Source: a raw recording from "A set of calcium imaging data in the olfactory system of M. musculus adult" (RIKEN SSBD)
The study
The authors use in vivo two-photon GCaMP imaging at several levels of the adult mouse olfactory system (sensory neurons, their axon terminals in glomeruli, mitral/tufted cells) to compare activity during nasal airflow and during odors at several dilutions.

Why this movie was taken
It is one recording of a collection, mostly narrow strips scanned at about 28 Hz to follow single sniff cycles. A tracheotomized mouse receives artificial sniffing (one cycle per 0.6 s, inferred) and benzaldehyde 1:100 (inferred from the file label) for 12 s. Stimulus times are not recorded; onset at about 55 s is inferred from sampled trials of the series. GCaMP3 (brighter when calcium rises) is in mitral/tufted cells, probably dendrites in glomeruli. Both panels show the same 417 x 24 µm strip. Top: fluorescence, lightly smoothed. Bottom: dF/F against the mean of 48-53 s, blurred: black no change, red +30%, yellow +80%, white +150% or more, blue -25%, cyan -50%. Frames are 0.105 s apart, each the mean of 3 scans, covering 48.0-75.9 s of an 81 s recording. No motion or bleaching correction; no breathing trace.

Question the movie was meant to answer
Does mitral/tufted calcium change around the odor period, where along the strip, in which direction, and with what time course relative to the sniff cycle?

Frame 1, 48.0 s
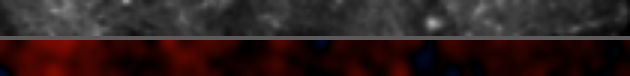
Mitral and tufted cells are the output neurons of the olfactory bulb, and in this strip GCaMP3 probably reports calcium mainly in their dendritic tufts inside glomeruli. In the mouse bulb, each glomerulus collects axons from sensory neurons expressing one receptor type; their glutamate release depolarizes the tufts, and calcium enters through NMDA receptors and voltage-gated channels. Periglomerular and granule cells inhibit the same circuit, so a glomerulus can be excited or suppressed. Sensory neurons also respond to airflow, probably mechanically, so sniffing clean air can drive these cells. Benzaldehyde will test how odor input adds to, or overrides, that airflow drive.

Here, about 7 s before the inferred odor onset, the output neurons are close to baseline. The mottled, fibrous fluorescence fits interwoven dendrites, with denser patches that may belong to different glomeruli; the compact bright spot, roughly 10 µm wide, could be a small tufted cell body or a thick dendrite. Calcium is slightly above the pre-odor mean in much of the strip, most in the dense patch near one end and its neighbour, while the bright spot's surroundings are flat or slightly lower. This could be one phase of an airflow-driven cycle, slow spontaneous activity or noise; one frame cannot separate them.

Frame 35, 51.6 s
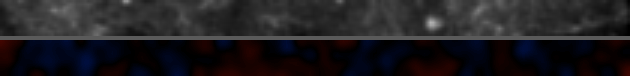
The output neurons are not silent before odor: a weak calcium ripple repeats about every 0.6 s, matching the inferred artificial sniff. In the dense patch near one end its crests fall near 48.4, 49.0, 49.7, 50.4, 50.9 and 51.5 s, typically reaching 3-10% above the pre-odor mean, with troughs a few percent below it. The fibrous dendrites between mid-strip and the bright spot crest in step and are largest at 49.8 s, about 11%. The bright spot barely takes part.

The pattern at 48.0 s therefore fits the flank of one airflow-driven cycle. Sensory neurons lock to airflow without odor, at least partly through mechanosensation (PMC7378796), and each pulse could depolarize many glomerular tufts together. The ripple nearly spares the bright spot and its height varies between territories and cycles, which suits neural activity better than a whole-strip brightness change, although tissue pulsation or blood flow at the sniff rate cannot be fully excluded. Glomeruli may differ in airflow sensitivity, and spontaneous activity may add to the variation. An odor response must exceed this background.

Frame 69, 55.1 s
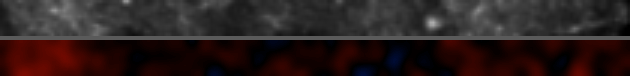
The output neurons continue their weak 0.6 s airflow ripple, and in the dense dendritic patch near one end the crests become larger. From about 5-7% below its pre-odor mean near 51.8-52.4 s, the patch crests at roughly 7% at 53.3 s, 12% at 53.9 s, 7% at 54.5 s and 11% at 55.1 s, falling back to baseline or just below between crests in all but the last of these intervals. Each sniff therefore seems to deliver a brief pulse of input that is cleared before the next; GCaMP3 has a half-decay near 0.2 s in cortical cells (PMC3465963), fast enough to follow this.

The dendrites beyond the bright spot ripple on the same cycle with a lag of about 0.05 s, but their largest crests, about 7-9%, come at 52.8 and 54.6 s. A shared airflow clock with locally varying gain suits separate glomeruli, each with its own sensory input, better than one whole-strip brightness change. The bright spot stays steady. No clear benzaldehyde response is visible yet; the crests remain within the range seen since 48 s.

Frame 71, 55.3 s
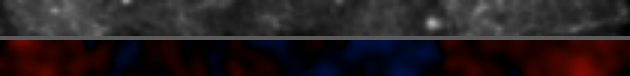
The output neurons show no clear benzaldehyde response yet; most of the strip is on the falling side of another weak airflow cycle. The dense patch near one end slips from about 11% at its last crest to 6% by 55.3 s, as it did after earlier crests, so a brief sniff-timed input being cleared explains it without any new event.

The dendrites between mid-strip and the bright spot slip to about 3% below baseline, a depth reached in several earlier troughs. They may simply be at a low phase of airflow drive; inhibition by periglomerular or other interneurons would need the dip to last. GCaMP3 shows suppression only where resting calcium leaves room to fall. Beyond the bright spot the outermost dendrites instead rise to about 8%. That goes against the falling phase elsewhere, but they crest slightly later than the dense patch in the airflow cycle and remain within their earlier range, so it cannot yet be tied to odor.

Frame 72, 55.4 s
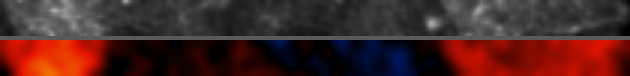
The output neurons now respond abruptly, and this is probably the first sniff carrying benzaldehyde. Within about 0.1 s, calcium in the dense patch near one end jumps from about 6% to 35% above baseline on average, while the dendrites beyond the bright spot rise together to about 20%. Both exceed every crest of the weak pre-odor airflow ripple, which stayed near or below 12%.

Such speed and synchrony suit a volley of sensory axon input releasing glutamate onto many tufts at once, with calcium entering through NMDA and voltage-gated channels. The sharp edges of both regions suggest two glomeruli, probably with different receptors that each respond to benzaldehyde. The dendrites between them stay near or slightly below baseline and the bright spot is steady, which argues against a whole-strip brightness change or large movement. Their dip predates this jump and is no deeper than an airflow trough, so it is not clearly lateral inhibition.

The far-end rise at 55.3 s may have been the leading edge of this response. A strong airflow response remains possible until later sniffs are seen.

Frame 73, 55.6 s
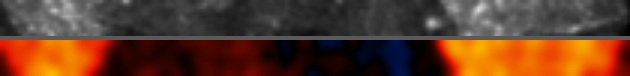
The tufts in both responding territories are still loading calcium, and the far one is now catching up. In about 0.1 s its mean dF/F climbs from about 20% to 53%, almost uniformly across some 110 µm. That is a plausible width for a single glomerulus and fits many tufts sharing one input. The dense patch at the other end climbs more slowly, from about 35% to 48%.

The far glomerulus thus lagged slightly in reaching this level, perhaps because its sensory neurons were recruited later; its crests also trailed the dense patch by about 0.05 s in the airflow ripple before odor. GCaMP3 itself needs time to rise, so part of this climb may be indicator lag after a brief volley.

The dendrites between stay close to baseline and their dip shrinks rather than deepens, giving no sign yet of lateral inhibition. The compact bright spot, just outside the far glomerulus's edge, remains steady; if it is a tufted cell body, it probably belongs to another glomerulus or has not yet been driven.

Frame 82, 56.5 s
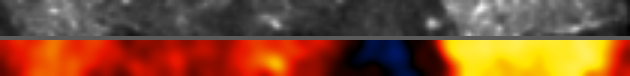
The output neurons now respond in two sniff cycles. Calcium in the dense patch peaks near 55.6 s (about 48%), falls to 26% by 56.0 s and peaks again near 56.3 s (55%). A weak ripple of this 0.6 s period was already present before odor, so benzaldehyde seems to enlarge each sniff's input severalfold rather than create a new rhythm.

The far glomerulus's first crest comes about 0.2 s after the dense patch's, near 55.8 s (80%); the second peaks with it, near 56.3 s. That second peak is higher, 100-110%: fresh input probably adds to calcium and GCaMP3 signal that had not decayed.

A third group, mid-strip around a small bent process, crests at 55.9 s and again near 56.4 s, reaching about 80% on the process, so my two-glomerulus reading was too small. Its lag suggests later input or slower recruitment. Dendrites between it and the dense patch begin a slower climb, from about 10% to 20%, with little fall between sniffs.

The dendrites just before the steady bright spot sit 2-4% below baseline with little of their former ripple, which makes suppression of their airflow drive more plausible.

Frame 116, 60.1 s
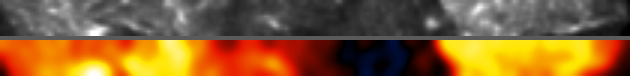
The response becomes a train of sniffs, one every 0.6 s, and two groups of dendrites settle into opposite phases. The far glomerulus swings between about 60-70% and 95-110% on each cycle, with the dense patch close behind or just ahead. Each volley is partly cleared before the next, so there is no held plateau.

The dendrites between the dense patch and the mid-strip process climb more slowly, from about 25% to half their final level by 57.2 s and a first peak near 100% at 59.0 s. They crest about 0.3 s after the far glomerulus, in its troughs, and dip as it peaks. A process at the dense patch's inner edge, near 150%, follows the same slow climb and probably belongs with them. Their opposite rhythm could mean that each odor volley also recruits interneurons that hold them down until it passes, or that their own input arrives late; inhalation-linked glutamate input does vary in latency (PMC8059884). Odor accumulating on less sensitive sensory neurons, or calcium summing across sniffs, could explain the build-up.

The dendrites before the bright spot return to near zero at 57.6-58.3 s, but little of their airflow ripple returns.

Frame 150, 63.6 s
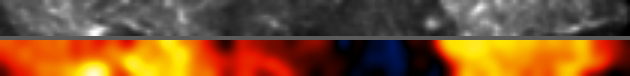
The output neurons have passed from recruitment to slowly weakening sniff-by-sniff responses while odor presumably continues. The late-recruited dendrites crest near 97% at 60.8 s, then average about 72% per cycle by 63.5 s. Far-glomerulus crests fall from roughly 95% to 80-85%, and its troughs from about 57% to 45%; dense-patch crests drop from about 72% to 60%. Mid-strip dendrites lose most in proportion since 59 s, from about 34% to 21%. The process at the dense patch's inner edge eases only slightly, staying above 130%.

This uneven decline argues against uniform bleaching and suggests adaptation at different rates. In olfactory sensory neurons, calcium-calmodulin desensitizes the transduction channels; periglomerular cells can also reduce transmitter release from their axon terminals. Either could trim each sniff's input. The build-up has stopped, so any odor accumulation has saturated or is being offset.

The drop around 62.5 s and recovery by 63.0 s in the far glomerulus are one ordinary sniff cycle, and the late-recruited dendrites crest in that trough. The dip before the steady bright spot persists, averaging only 3-4% and about 7% at its deepest on average, compatible with weak sustained suppression.

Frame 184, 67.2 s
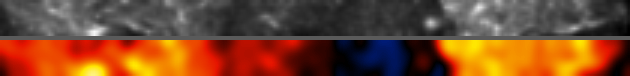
The output neurons keep responding to every sniff, but each volley now seems to bring in less calcium. Far-glomerulus crests ease from about 80-85% to 73% and its troughs to about 33%; dense-patch crests sag to below 50%. The late-recruited dendrites decline from about 72% to 60% per cycle while still cresting in the far glomerulus's troughs. The process at the dense patch's inner edge slips to about 115%. Mid-strip dendrites fall to about 16% with little rhythm left. The far glomerulus's dip and rebound around 66.6 s are part of its regular cycle, so slow adaptation on a steady sniff rhythm describes this better than input that varies between sniffs.

The dip before the steady bright spot deepens slightly from 64.8 s, to about 5% on average, and remains some 40 µm wide. It grows while its excited neighbours weaken, so inhibition simply scaled to their activity fits poorly. Sustained interneuron activity, reduced airflow drive or slight bleaching remain possible.

A 12 s odor would end about now. The twentieth far-glomerulus crest, at 67.1 s, is of normal size, so odor input probably persists or has only just stopped.

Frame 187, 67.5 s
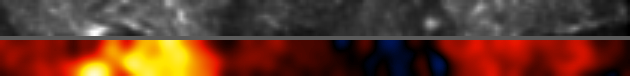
The strip's output neurons now split: the far glomerulus is losing calcium quickly while the late-recruited dendrites gain it. In 0.3 s the far tufts fall from about 60% to 21%, and the outer dense patch (38% to 19%) and mid-strip dendrites fade too. A fall after each crest is normal here, but the far tufts and dense patch are now below any trough since odor began. Coming about 12 s after the first response, this is probably odor offset; the next sniff, due near 67.7 s, will test it. The rate suits GCaMP3 decaying as calcium is pumped out after input stops.

The late-recruited dendrites instead climb from about 55% to 77%, and the process at the dense patch's inner edge rises from about 115% to 135%. They have crested in the far glomerulus's troughs throughout odor, so part of this is their usual phase, yet they already exceed their recent crests near 71%. Release from inhibition as their neighbours quiet fits this well; lingering sensory input is also possible. My idea that they follow less sensitive sensory neurons now looks weaker: falling odor should silence those first. The weak dip breaks up slightly.

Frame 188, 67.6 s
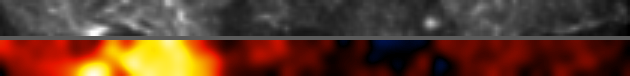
The far glomerulus has lost nearly all its odor-evoked calcium, while the late-recruited dendrites keep climbing. The far tufts fall from about 21% to 11% across their width, the lowest since the response began, which strengthens the case that their odor drive has stopped. Their successive losses, about 13, 13 and 11 points per 0.1 s, have hardly slowed, whereas a simple decay back to the pre-odor level would be levelling off; they may be heading below it through inhibition or reduced airflow drive.

The late-recruited dendrites gain another 13 points to about 90%, their highest since about 61.4 s. A rise that accelerates as neighbouring odor drive disappears is what release from odor-driven inhibition would produce, although lingering input could add to it.

The outer dense patch rises from about 19% to 25%. Coming roughly 0.5 s after its last odor crest and about the size of a pre-odor ripple, this may be airflow driving it again; the far tufts do not share it. The dip before the steady bright spot is gone, possibly as weak suppression lifts, but it has fluctuated this much before.

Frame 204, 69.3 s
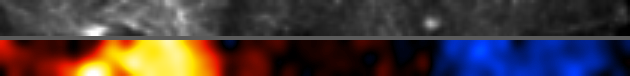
Odor offset now splits the output neurons in opposite directions. The late-recruited dendrites surge to about 105% at 67.8 s, well above their recent 55-75% and matching their highest level during odor, then hold near 85-105%. This is an offset response, best explained so far by release from inhibition that each odor volley imposed; lingering odor or rebound depolarization may prolong it. Offset responses are known but rare, about 2% of responding glomerular regions in one survey (PMC3578271).

The far glomerulus instead crosses baseline by 67.9 s and levels off about 16% below it, 20-25% in places. Its deficit fills nearly the territory that odor excited while the bright spot stays steady, so general bleaching or defocus fits poorly. One exponential of about 0.4 s describes the whole fall, and almost no sniff ripple remains. Adapted sensory neurons may be failing to supply airflow drive; lasting inhibition or afterhyperpolarization could also contribute.

Airflow still reaches other glomeruli: the outer dense patch, near 10-15%, crests weakly at 68.3 and 68.9 s, and the dendrites before the bright spot swap their dip for sniff-spaced rises of 10% and 16% at the same times.

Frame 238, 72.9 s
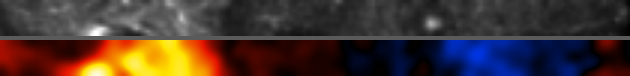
The output neurons are recovering slowly and unevenly, and airflow drive is returning to the far glomerulus. Its outer half climbs from about 15% below its pre-odor level to about 5% below, with small crests near 70.9, 71.5, 72.1 and 72.8 s, one per sniff; the half nearer the bright spot stays about 14% below with a fainter ripple. Recovery over seconds is too slow for GCaMP3 kinetics alone. Returning ripple together with rising calcium fits sensory neurons regaining sensitivity to airflow as adaptation wears off, or inhibition fading. Tufts sharing one input should recover together, so this territory may contain more than one glomerulus, although both halves kept nearly the same phase during odor.

The late-recruited dendrites ease from about 97% to 74%, and the process at the dense patch's inner edge stays above 120%, some 5 s after the inferred odor offset. Lingering odor on sensitive receptors or prolonged dendritic depolarization could sustain them. Mid-strip dendrites hover near baseline. The dendrites before the bright spot show brief sniff-timed transients, up to 18% at 71.4 s, larger than their pre-odor ripple.

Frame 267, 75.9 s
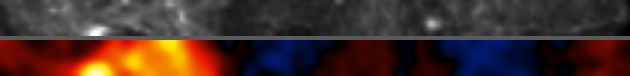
Ongoing airflow-locked activity is back in the output neurons while the odor's after-effects fade slowly. The fibrous dendrites between mid-strip and the bright spot rise in two successive sniffs, to about 17% at 73.7 s and 25% at 74.3 s, falling to about 8% between them, then shrink to 8% by 74.9 s. They rippled on the sniff cycle before odor but were nearly flat during it, so odor probably damped their airflow-driven activity, through inhibition or by altering their sensory input. The uneven height of these transients suggests spontaneous excitability also gates each response.

The far glomerulus's outer half reaches baseline with a clear 0.6 s ripple of about ±4%, similar to before odor; its inner half recovers to roughly 8% below. Mid-strip dendrites, also excited earlier, end only about 4% below baseline, too little to call after-suppression. The late-recruited dendrites ease unevenly from about 70% to near 50% at 75.2 s, then rebound to 60-70%, and the process at the dense patch's inner edge stays above 110%. About 8 s after the inferred offset, this favors lingering odor drive or prolonged depolarization; sideways tissue shift stays within about 1.5 µm, though a slow change in depth cannot be excluded.

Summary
Mitral and tufted cells collect sensory input in glomerular tufts, and GCaMP3 reports the calcium that this input and local inhibition leave there. From 48.0 to 55.3 s most output neurons carried a weak ripple of a few percent every 0.6 s, probably airflow drive. At 55.4 s calcium jumped in the dense patch at one end and in the far glomerulus beyond the bright spot, probably on the first odor-carrying sniff. Both then crested on every sniff, twenty times in the far glomerulus by 67.1 s, with crests that weakened as adaptation would predict. Mid-strip dendrites joined from 55.8 s and faded most. Dendrites beside the dense patch built up over several sniffs to about 100% by 59.0 s and crested in the far glomerulus's troughs. At the inferred offset the far glomerulus fell with a time constant near 0.4 s to about 16% below baseline, then partly recovered. The late-recruited dendrites instead surged from 55% to 105% by 67.8 s and remained about 60% above baseline at 75.9 s. A stretch before the bright spot lost its ripple during odor and regained it afterwards. Three repeat trials of this field show the same main pattern, including the offset surge.

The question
The movie answers this largely. Calcium changes around the inferred odor period: it rises in the dense patch, the late-recruited dendrites, the mid-strip dendrites and the far glomerulus, and stays near or slightly below baseline before the bright spot (55.4, 60.1 s). Onset takes 0.1-0.2 s at both ends but about 2 s to half-height in the late-recruited dendrites. Sniff coupling is clear: the period is 0.60 s before, during and after odor, and during odor the far glomerulus swings by about 40 points per sniff (57.5-67 s). The dense patch leads it by about 0.05 s, while the late-recruited dendrites crest about 0.3 s after it, nearly in opposite phase. After offset the far glomerulus falls below baseline while those dendrites rise (67.6, 67.8, 69.3 s). Without breathing and valve traces, which part of the sniff each crest belongs to and the true odor latency remain unknown.

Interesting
First, the late-recruited dendrites are out of step with their neighbours during odor and surge when odor ends. One explanation covers both: each odor volley excites them but also recruits inhibition that holds them down until it passes; periglomerular cells can provide such feedforward inhibition (PMC4919110). Late-arriving input could explain the phase but not easily the surge. I am confident of the pattern, which recurs in repeat trials, and moderately confident of inhibition. Their persistence for 8 s needs something more, such as lingering odor or prolonged depolarization. Blocking GABA receptors, and imaging sensory terminals in the same glomeruli, would separate these.

Second, the far glomerulus undershoots and loses nearly all its sniff ripple, and its outer half regains both calcium and ripple first. Adapted sensory neurons supplying less airflow drive would explain this well; lasting inhibition could add. The undershoot is reproducible. Stopping airflow after odor would test this, and receptor-tagged axons would show whether there are two glomeruli.

Third, the unexcited dendrites before the bright spot ripple by about 4% before odor, under 1% during it, and 4% again near the end, so odor probably damps their airflow-driven activity. Confidence is moderate. Repeated odor and clean-air trials with recorded airflow would test it.

